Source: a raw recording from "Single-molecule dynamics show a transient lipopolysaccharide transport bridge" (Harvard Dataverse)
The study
The authors film single dye-labelled subunits (LptA, B, C, D or E) of the machine that carries LPS from the inner to the outer membrane, in bacteria inferred to be live Escherichia coli. The collection compares subunits and conditions, including induced LptC variants and LpxC inhibition, each with controls.

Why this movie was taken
It is one of several control recordings. Cells carry arabinose-inducible extra wild-type LptC but received no arabinose; matching movies have it induced. Yellow to white is labelled LptA, the periplasmic subunit (tag and dye unknown), in TIRF, which lights only the cell side next to the coverslip. Blue is cell bodies from one inverted phase-contrast still taken about 20 s earlier and repeated in every frame, so it cannot show change and may be offset. 150 frames, 0.10 s apart (100 ms exposure), 0 to 15.2 s, the start of a 51 s recording; no stimulus recorded. Spot-rich 30.7 µm crop, 0.080 µm per pixel, lightly smoothed, static background subtracted, fixed contrast (brightest objects saturate), no bleach or drift correction. Spots may vanish by bleaching, blinking or leaving the lit zone; some may be dye on the glass.

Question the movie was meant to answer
How do labelled LptA spots behave over time, in position and persistence, when extra LptC is not induced?

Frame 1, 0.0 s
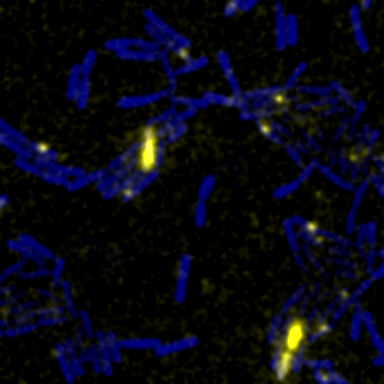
LptA is the periplasmic link in the machine that supplies E. coli's outer membrane with LPS. From other work, the ATP-driven LptB2FG complex extracts LPS from the inner membrane and passes it to LptC. LPS then moves along a bridge of LptA's β-jellyroll domains to LptD/E, which inserts it into the outer leaflet. LptA docked at both ends should be nearly immobile, whereas free LptA should cross much of a cell within one 100 ms exposure and blur into haze. Spot position and persistence can therefore suggest bridge assembly and lifetime. Extra LptC could alter the number of docking sites; without arabinose, these cells give the baseline.

At the start, labelled LptA is sparse: roughly ten compact spots lie on or beside cells, mostly in the microcolonies, and many cells show none. Light gathered this tightly suggests molecules that are slow or held, possibly in bridges, but one frame cannot separate these from dye on the glass. Faint haze over some crowded cells could be mobile LptA or cell autofluorescence. Two saturated, elongated objects are far too bright for single molecules. The left one is about 3 µm long; the lower right one is nearly 5 µm long in two lobes, as in a dividing cell or two cells end to end. They are probably heavily labelled or damaged, dye-filled cells and say little about bridges.

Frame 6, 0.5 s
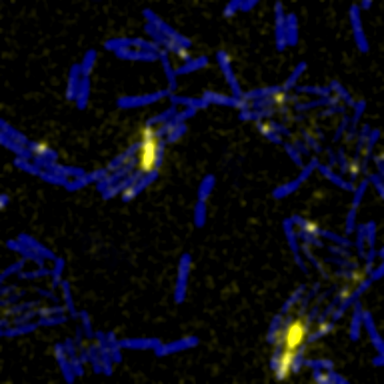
Several labelled LptA molecules stay held for the whole half second: the brighter spots beside the left-hand cell chain, in the upper group and in the right-hand microcolonies keep their positions within about a spot width. Free periplasmic LptA should wander roughly a micrometre or more in that time, and even a typical inner-membrane protein a few tenths. This stillness therefore fits LptA docked in a bridge, probably anchored through LptD in the nearly immobile outer membrane. Dye stuck to glass would look the same, and half a second says little about lifetime.

A second, less steady population is hinted at in the right-hand colony. There, weak signal shifts among neighbouring cells and sharpens into a spot almost 1 µm from its earlier position, which could be one LptA molecule slowing or different molecules lighting up in turn. A dim neighbour of a bright, stationary spot is lost only in the last frame, too briefly to separate unbinding from bleaching or blinking.

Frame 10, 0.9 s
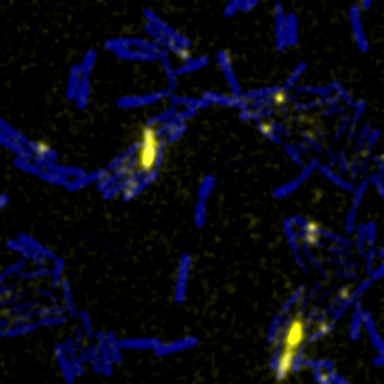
A labelled LptA molecule probably slows or docks in the right-hand colony while two others drop out of view, so the visible set turns over around a steady core. Beside the bright held spot, weak signal at 0.7 s becomes a distinct second spot about 1 µm away by 0.8 s and stays put at 0.9 s. The first spot remains, so it did not simply move. Capture of diffusing LptA by a free LptC or LptD site would look like this, but so would a dye leaving a dark state, and two or three frames cannot show a lasting bridge.

Elsewhere in these colonies, one spot fades by 0.6 to 0.7 s and another by 0.8 s, with no clear track leading away. LptA release into fast diffusion, bleaching or blinking all remain possible. Most other bright spots hold position, extending the immobile state to about 0.9 s, although dye on the glass is still not excluded.

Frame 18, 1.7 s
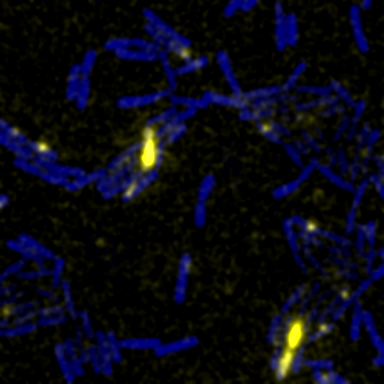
The held LptA population loses one of its brightest members, while a mobile population becomes easier to see. In the upper part of the right-hand colonies, a spot still bright at 1.0 s leaves only a faint, broadened trace at 1.1 s, displaced by about 0.2 µm, and is gone by 1.2 s. It has not returned by 1.7 s. Single-dye bleaching or a long blink fits, but release into fast diffusion would smear the last light in just this way. The putative docking event now looks weaker: its spot is gone by 1.0 s, after only two or three frames, suggesting a brief pause or blink rather than a stable bridge.

Mobile LptA probably explains the signal that comes and goes near one pole of an isolated cell from 1.1 s, the signal that shifts along the short cell beside the upper group from 1.3 s onward, and the streak along a cell below the left saturated object at 1.7 s. A new spot in the left-hand chain appears by 1.6 s. At least four other compact spots keep their places, extending immobility to 1.7 s for these molecules, or for dye on glass.

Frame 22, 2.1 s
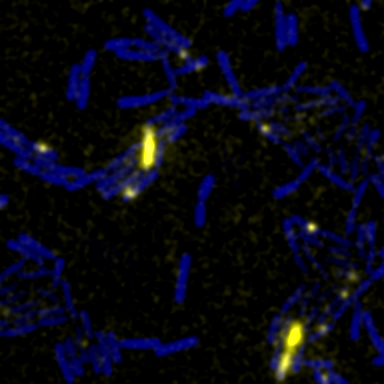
A mobile LptA molecule probably slows beside one already held near a cell pole, giving the clearest candidate for capture so far. In the cell below the left saturated object, a compact spot has kept this polar place at steady brightness since 0.0 s. Signal drawn out along the cell by about 1 µm at 1.7 to 1.8 s gathers into that spot by 1.9 s, making it about twice as bright as before. It peaks at 2.0 s and has hardly moved or fallen below double by 2.1 s. A second dye joining the first would do this. In other work LptD is clustered in an immobile outer membrane (PMC11912417), so neighbouring docking sites, or a second LptA in the same bridge, are plausible. A brief pause at the pole is not excluded.

Other LptA signals are short-lived: the newer spot in the left-hand chain is lost by 1.9 s, and a weak one at the pole of an isolated cell by 2.0 s, through motion, bleaching or blinking. The bright spots in the left-hand chain, upper group and right-hand colonies remain fixed, extending the held state, or glass-bound dye, to 2.1 s.

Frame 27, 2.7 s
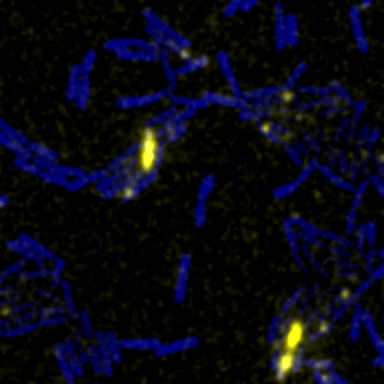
The newcomer LptA at the pole below the left saturated object now looks captured rather than briefly paused. The spot stays compact and about twice its original brightness from 2.2 to 2.5 s, then dims part-way at 2.7 s, so two molecules have probably shared this pole for about 0.8 s. Free periplasmic LptA should leave a pole within a frame or so, and LptA on LptC alone should drift with the inner membrane, so attachment to LptD, directly or through a bridge, is probable. Successive visitors could still replace one another.

Two long-held LptA spots are meanwhile lost: those in the left-hand chain and at the top of the lower right-hand colony persist to 2.3 s and are gone by 2.4 s. Neither visibly moves off, which favours bleaching or blinking over slow escape, but fast release remains possible. Their visible dwell is therefore only a lower limit on binding time.

A new spot emerges in the upper right-hand colony at 2.5 to 2.7 s. The bright spot at that colony's edge stays fixed, while LptA on the short cell by the upper group fades and returns spread along it, consistent with mobility.

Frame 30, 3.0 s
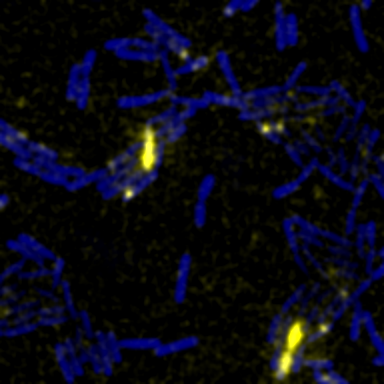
The second LptA at the pole below the left saturated object remains held: the spot is back to about twice its original brightness, compact and in place through 3.0 s. The newcomer's apparent dwell is now about 1.1 s, strengthening the case for docking over a pause, although exchange between molecules in that spot is still possible. By contrast, LptA in the upper right-hand colony, which emerged at 2.5 to 2.7 s, creeps some 0.2 to 0.3 µm by 2.9 s and has largely faded by 3.0 s. Slow drift is what LptA carried by LptC in the fluid inner membrane should show, without an outer-membrane anchor, but drift in a crowded colony could also be two molecules.

Beside the steady spot at that colony's edge, shifting weak signal becomes a distinct second spot about 1 µm away at 3.0 s. A mobile LptA slowing, or a dye leaving a dark state, is plausible. LptA on the short cell by the upper group shifts from its outer end toward mid-cell at 3.0 s, supporting a mobile pool.

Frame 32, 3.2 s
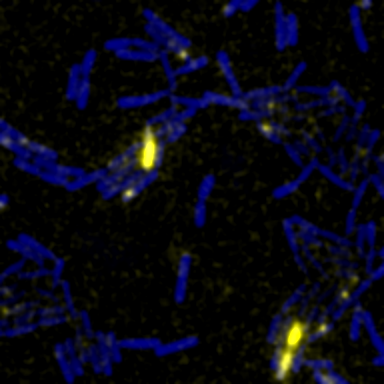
LptA near the steady spot at the right-hand colony's edge does not settle. The second spot that had appeared about 1 µm away at 3.0 s is gone by 3.1 s, when only diffuse signal lies among the neighbouring cells, and a weak spot emerges nearly 2 µm away at 3.2 s. One LptA escaping a brief encounter and slowing elsewhere could do this, but the cells are packed too tightly to show a continuous path, so separate blinking molecules fit equally well.

On the short cell by the upper group, spread LptA signal condenses near mid-cell at 3.1 s, then fades by 3.2 s, which suggests another pause too brief for a stable bridge.

The pole below the left saturated object still carries about two molecules' worth of light, extending the newcomer's apparent dwell to about 1.3 s. In the lower right-hand colony, two spots have kept their places since 0.0 s with no more than frame-to-frame flicker, so they belong to the long-held LptA, or to dye on the glass.

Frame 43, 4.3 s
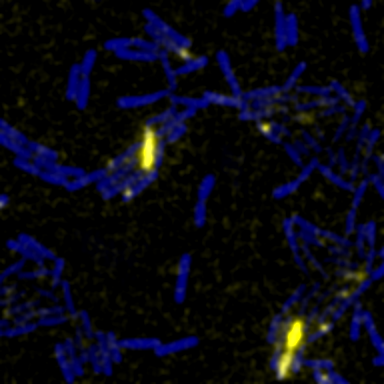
The pole below the left saturated object loses one of its two LptA molecules. Its spot stays well above its starting brightness until 3.6 s, drops to about the original level at 3.7 s without moving, and stays there through 4.3 s. The newcomer therefore stayed about 1.7 s before unbinding, bleaching or going dark, while another LptA remained held.

LptA in the lower right-hand colony shows held and mobile behaviour side by side. Its two long-held spots stay in place. Within about 2 µm of one of them, other LptA signal keeps shifting, gathers into a spot at 3.9 s, then spreads over nearly 2 µm at 4.3 s, as expected of a molecule moving during the exposure. Higher in this colony, a spot appears by 3.4 s, weakens in place and is lost by 3.9 s, through an unstable encounter, bleaching or blinking.

Beside the steady spot at the upper right-hand colony's edge, a second spot returns a little over 1 µm away from 3.4 to 3.7 s, within about 0.4 µm of where one stood at 3.0 s. A repeated visit to one neighbourhood or a blinking, slowly moving dye would both fit.

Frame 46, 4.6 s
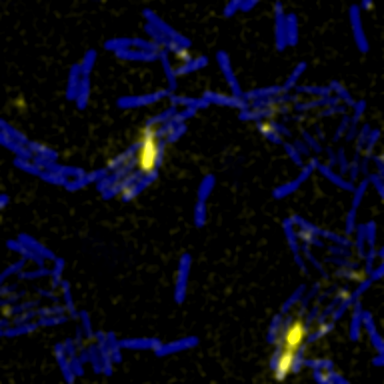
Held LptA does not visibly change in these few frames. The single remaining molecule at the pole below the left saturated object dims slightly at 4.6 s, but within its usual flicker, so nothing here reports release. The steady spots in the upper group and at the upper right-hand colony's edge persist, and among the cells beside the left saturated object a weaker spot has kept its place since 3.7 s. A weak, diffuse LptA signal inside the right-hand colony is lost by 4.4 s.

Both saturated cells keep their outlines and their mean brightness. Light near their ends flickers from frame to frame, hardly more than photon noise would give, so movement of labelled LptA or loose dye inside them is possible but not shown.

A spot brightens at 4.6 s in open space where the still shows no cell, having been faintly present in the same place. This is probably dye on the glass, so some fixed spots elsewhere could be glass-bound too.

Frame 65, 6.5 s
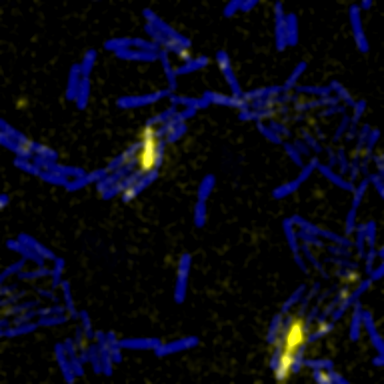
One of the longest-held LptA molecules is lost: the spot at the upper right-hand colony's edge stays fixed to about 5.4 s, then is gone by 5.5 s and has not returned by 6.5 s. Disappearing in place without a track favours bleaching, though release into fast diffusion is possible, so about 5 s is a minimum dwell.

LptA at the pole below the left saturated object stays held. Its spot doubles in brightness for a single frame at 5.1 s, probably a passing second molecule or a flicker.

Elsewhere LptA only pauses. In an isolated cell it gathers in one half of the cell from 4.8 to 5.2 s and is then lost. In the lower right-hand colony, beside two spots that stay put, signal is compact at 5.9 s, lies about 0.6 µm away by 6.1 s, lingers there to 6.4 s and has shifted again by 6.5 s, so this molecule slows without being firmly held. LptA also appears near the pole of a cell beside the upper group by 6.2 s, and for two frames near 4.8 s where the bright upper-colony spot was lost at 1.1 s. The probable glass-bound dye fades and returns in place, a reminder that blinking alone can mimic release and rebinding.

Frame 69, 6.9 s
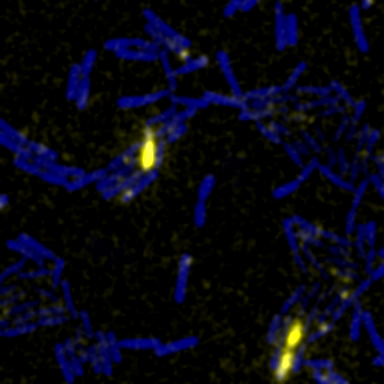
LptA in the lower right-hand colony keeps moving rather than staying docked. The spot that lingered from 6.1 to 6.4 s is compact but displaced at 6.5 s, dims and blurs at 6.6 s, spreads into a broad patch at 6.7 s and draws out into two weak lobes by 6.8 to 6.9 s, about 1 µm apart at the end. Bleaching would simply extinguish the dye, so spreading signal favours LptA diffusing along one cell, probably after a weak hold gave way, although two molecules could look similar. The two neighbouring spots stay fixed, so focus or stage drift cannot explain it.

Other encounters are also short: LptA at the pole of the cell beside the upper group is gone by 6.6 s, after roughly 0.4 s, a spot appears at the outer end of the nearby short cell at 6.8 s and weakens by 6.9 s, and one reappears near a pole of the isolated cell at 6.9 s. By contrast, LptA in the upper group and at the pole below the left saturated object stays in place, as it has since 0.0 s.

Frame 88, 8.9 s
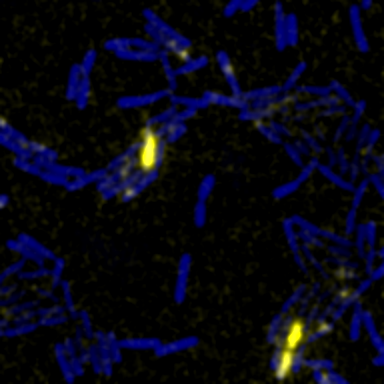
Mobile LptA keeps exploring the lower right-hand colony without settling, while bound molecules nearby stay put. Near that colony's upper tip, diffuse signal gathers into a compact spot by 7.5 s, shifts and elongates at 8.0 to 8.3 s, blurs at 8.6 s and is gone by 8.9 s. The mobile signal of 6.5 to 6.9 s is compact again at 7.1 to 7.2 s, with a second lobe about 1 µm away, then vanishes; weak diffuse signal returns there at 8.5 s and 8.9 s. One molecule shuttling between these sites is unlikely, because they are about 4 µm apart and probably in different cells, so brief, repeated encounters by several LptA molecules fit better.

The colony's two fixed spots, the upper-group spot and LptA at the pole below the left saturated object persist to 8.9 s, the last with no more than flicker. LptA leaves the isolated cell's pole by 7.5 s. At the upper right-hand colony's edge, where the steady spot was lost, LptA reappears at 8.7 s but moves about 0.6 µm by 8.9 s, so the site is not simply refilled. In a cell right of the upper group, a compact spot at 7.8 s disappears and another appears close by at 8.9 s, too new to call docked.

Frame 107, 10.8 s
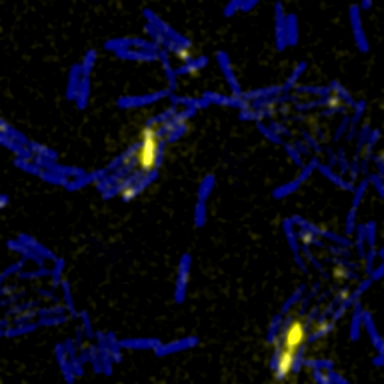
An isolated cell gives a clear case of mobile LptA: with no neighbours to confuse it, signal is compact near one pole at 9.5 s, lies almost 1 µm nearer mid-cell at 9.8 s, then spreads weakly along the cell through 10.8 s. A molecule pausing and then diffusing through the periplasm fits. On the short cell beside the upper group, LptA similarly appears at opposite ends at 9.2 and 9.5 s, then near mid-cell at 10.8 s.

At the pole below the left saturated object, a second LptA again seems to join the held one: from 10.1 s the spot is about half as bright again and stretched along the cell, and it becomes compact by 10.8 s. At the lower right-hand colony's upper tip, LptA returns to one site at 9.2 s and again at 10.3 to 10.8 s. A second spot about 1.5 µm away coexists at 10.5 s, so at least two molecules are involved. Blinking of one held dye or repeated visits to a docking site could explain the return.

LptA in the upper right-hand colony holds a new position from 10.1 to 10.5 s, then wanders by up to about 0.5 µm, a pause rather than firm docking. A dim spot in the upper group, fixed since 0.0 s, is lost at 10.7 s. The new spot right of the upper group is lost by 9.5 s.

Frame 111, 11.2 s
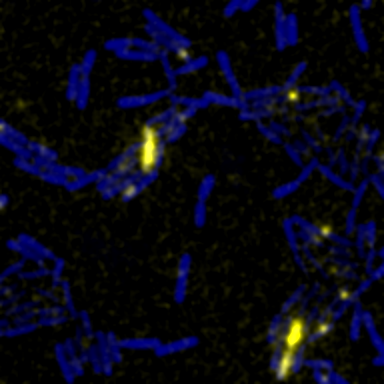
LptA encounters its possible docking sites many times, but most of these encounters are brief. In the cell right of the upper group, signal becomes compact at 10.9 s, holds nearly the same place to 11.1 s and is gone by 11.2 s. A stay of about 0.3 s suggests a failed engagement, although bleaching or blinking could also end it. LptA at mid-cell in the short cell beside the upper group is lost even sooner, by 10.9 s.

In the upper right-hand colony, the wandering spot vanishes at 10.9 s, returns nearby, and is lost by 11.2 s. About 3 µm away, another LptA emerges at 11.0 s and brightens in place, perhaps a new capture or a dye unblinking.

At the lower right-hand colony's upper tip, signal reappears about 1.6 µm from the 10.8 s spot and sharpens, while weak signal returns near the original site, again implying several molecules. The upper-group spot and the colony's two fixed spots persist. LptA at the pole below the left saturated object remains too, brighter than its usual level, nearly twofold at 11.0 s, and stretched along the cell at times, as if a second molecule is still lingering beside the held one.

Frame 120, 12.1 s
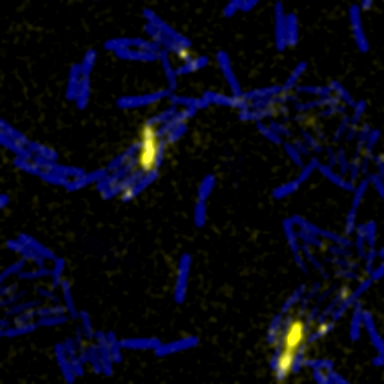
LptA's recent candidate captures in the right-hand colonies do not last. In the upper one, the spot that emerged at 11.0 s falls sharply by 11.4 s, lingers weakly in place to 11.7 s and is gone by 11.8 s. One dye bleaching should go out in a single step, so fading in place suggests two molecules, fast blinking or movement away from the coverslip.

At the lower colony's upper tip, two LptA spots about 1.5 µm apart coexist at 11.4 to 11.5 s. One is lost by 11.6 s; the other holds to 11.8 s and is almost gone by 12.0 s. Separate brief encounters fit, but bleaching or blinking would look the same.

LptA in the isolated cell gathers near mid-cell at 11.5 s and is lost by 12.1 s, another short pause. At the pole below the left saturated object, the extra light goes by 11.6 s, leaving the spot at its original brightness: the visitor has gone and the held LptA remains. The upper-group spot persists. One of the lower colony's two fixed spots, the one nearer the saturated cell, is about 1.5 times as bright as before from 11.1 to 12.1 s without moving. Since the other is not, a second LptA at that site or a change in the dye is likelier than focus.

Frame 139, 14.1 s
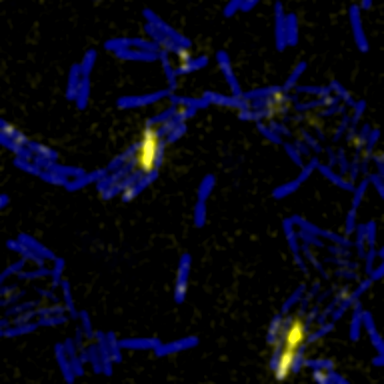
Mobile LptA reappears in the isolated cell, so its loss by 12.1 s was not necessarily the end of that molecule. Signal returns just past mid-cell at 12.4 to 12.8 s, is lost, then gathers toward the opposite pole from 13.5 s and stays to 14.1 s, roughly 0.7 µm away. One LptA diffusing through the periplasm and slowing fits, though a second molecule could have appeared. A dim spot that flickers at one fixed place on this cell's edge is separate, perhaps dye on the glass. On the short cell beside the upper group, signal similarly goes from the outer end at 13.8 s to the inner end at 14.1 s.

The brighter fixed spot in the lower right-hand colony dims at 12.2 s and is lost by 12.3 s without a track, favouring bleaching. The other remains at its usual brightness. At the colony's upper tip, LptA is compact from 12.4 to 12.8 s but gone by 13.1 s, another short encounter.

In the left-hand chain, a new spot wanders slightly from 13.5 s. A spot in the upper right-hand colony at 14.1 s is too recent to call docked, but it lies within about 0.2 µm of the bright spot lost at 1.1 s, so LptA may revisit that site. The upper-group spot and polar LptA persist, as they have since 0.0 s.

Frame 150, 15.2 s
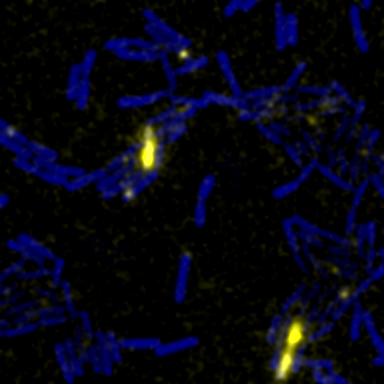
LptA ends this interval as it began: a few molecules are held for many seconds, while most encounters last tenths of a second. In the isolated cell, LptA stays in the half of the cell it reached by 13.5 s until about 14.5 s, weakens by 14.7 s and is then lost. A faint signal at the opposite pole at 15.2 s could be the same molecule after crossing the periplasm, but one frame cannot show that. LptA at the pole of the cell right of the upper group is compact only around 14.5 s, and the new upper right-hand colony spot is gone by 14.3 s, so neither docked stably.

LptA in the left-hand chain now looks steadier: one spot keeps its place for about a second beside another that wanders by a few tenths of a micrometre. The remaining fixed spot in the lower right-hand colony, the single LptA at the pole below the left saturated object and the upper-group spot have each kept their places for the whole 15.2 s, at little changed brightness. Without extra LptC, long-lived bridges therefore probably coexist with mobile LptA, though bleaching, blinking and glass-bound dye prevent reading true binding lifetimes directly.

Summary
LptA completes the periplasmic bridge that carries LPS from LptB2FG and LptC to LptD/E. Sparse labelled LptA showed two behaviours here. Three spots stayed fixed from 0.0 to 15.2 s: in the upper group, at the pole below the left saturated object and in the lower right-hand colony. Their centres scattered by only 0.03 to 0.05 µm. In other work a model inner-membrane protein diffuses at about 0.2 µm²/s (PMC4276291), which would carry it some 0.6 µm in half a second, whereas outer-membrane proteins are immobile (PMC11912417). This stillness therefore fits LptA anchored through LptD, or dye on glass, better than LptA on LptC alone. Other held spots were lost, by 1.2 s, 2.4 s (two), 5.5 s, 10.7 s and 12.3 s, as bleaching or fast release would produce. Mobile LptA probably moved along the short cell by the upper group, in the isolated cell (9.5 to 14.1 s) and in one part of the lower right-hand colony, usually pausing for tenths of a second.

At the occupied pole, a mobile LptA joined at 1.7 to 1.9 s, roughly doubled the light, and was gone by 3.7 s; a second visit ran from 10.1 to 11.5 s.

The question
The movie answers this partly. Without induced extra LptC, some LptA spots keep their position within a small fraction of a spot width for seconds, and a few last the whole interval (compare 0.0, 4.6, 10.8 and 15.2 s). Many others last about 0.1 to 1 s, and some spread or reappear elsewhere in the same cell (6.5 to 6.9 s, 9.5 to 14.1 s). A second uninduced recording shows the same mix. This fits long-lived bridges alongside mobile LptA and brief encounters. True binding lifetimes stay unresolved because bleaching and blinking shorten them, glass-bound dye mimics docking (4.6 s), and successive molecules can occupy one site. The effect of LptC needs the induced movies, analysed identically.

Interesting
1. A second LptA arrived at an already occupied polar site and left about 1.7 s later (1.9 to 3.6 s), returning the light to its starting level. This could be neighbouring bridges in an LptD cluster, or two LptA molecules in one bridge. Confidence is moderate that a second molecule came, low for its binding partner. Two-colour imaging with LptD and step-counting of single dyes would test it.

2. LptA signal returned to within about 0.2 µm of the same places, including the lower right-hand colony's upper tip (9.2, 10.3 to 10.8 and 11.4 s) and the site of the bright upper-colony spot lost at 1.1 s (4.8 and 14.1 s). Lasting docking sites that LptA revisits could do this; blinking is equally likely. Confidence is low to moderate. Blinking measured in fixed cells would separate them.

3. Some LptA was slow without being fixed, creeping or shifting by 0.2 to 0.6 µm between tenths-of-a-second pauses (2.7 to 2.9 s, 5.9 to 6.9 s). This could be LptA carried by LptC in the inner membrane, a partial bridge. Confidence is low, from few events in packed cells. Tracking LptC alongside LptA in isolated cells, with shorter exposures, would test it.

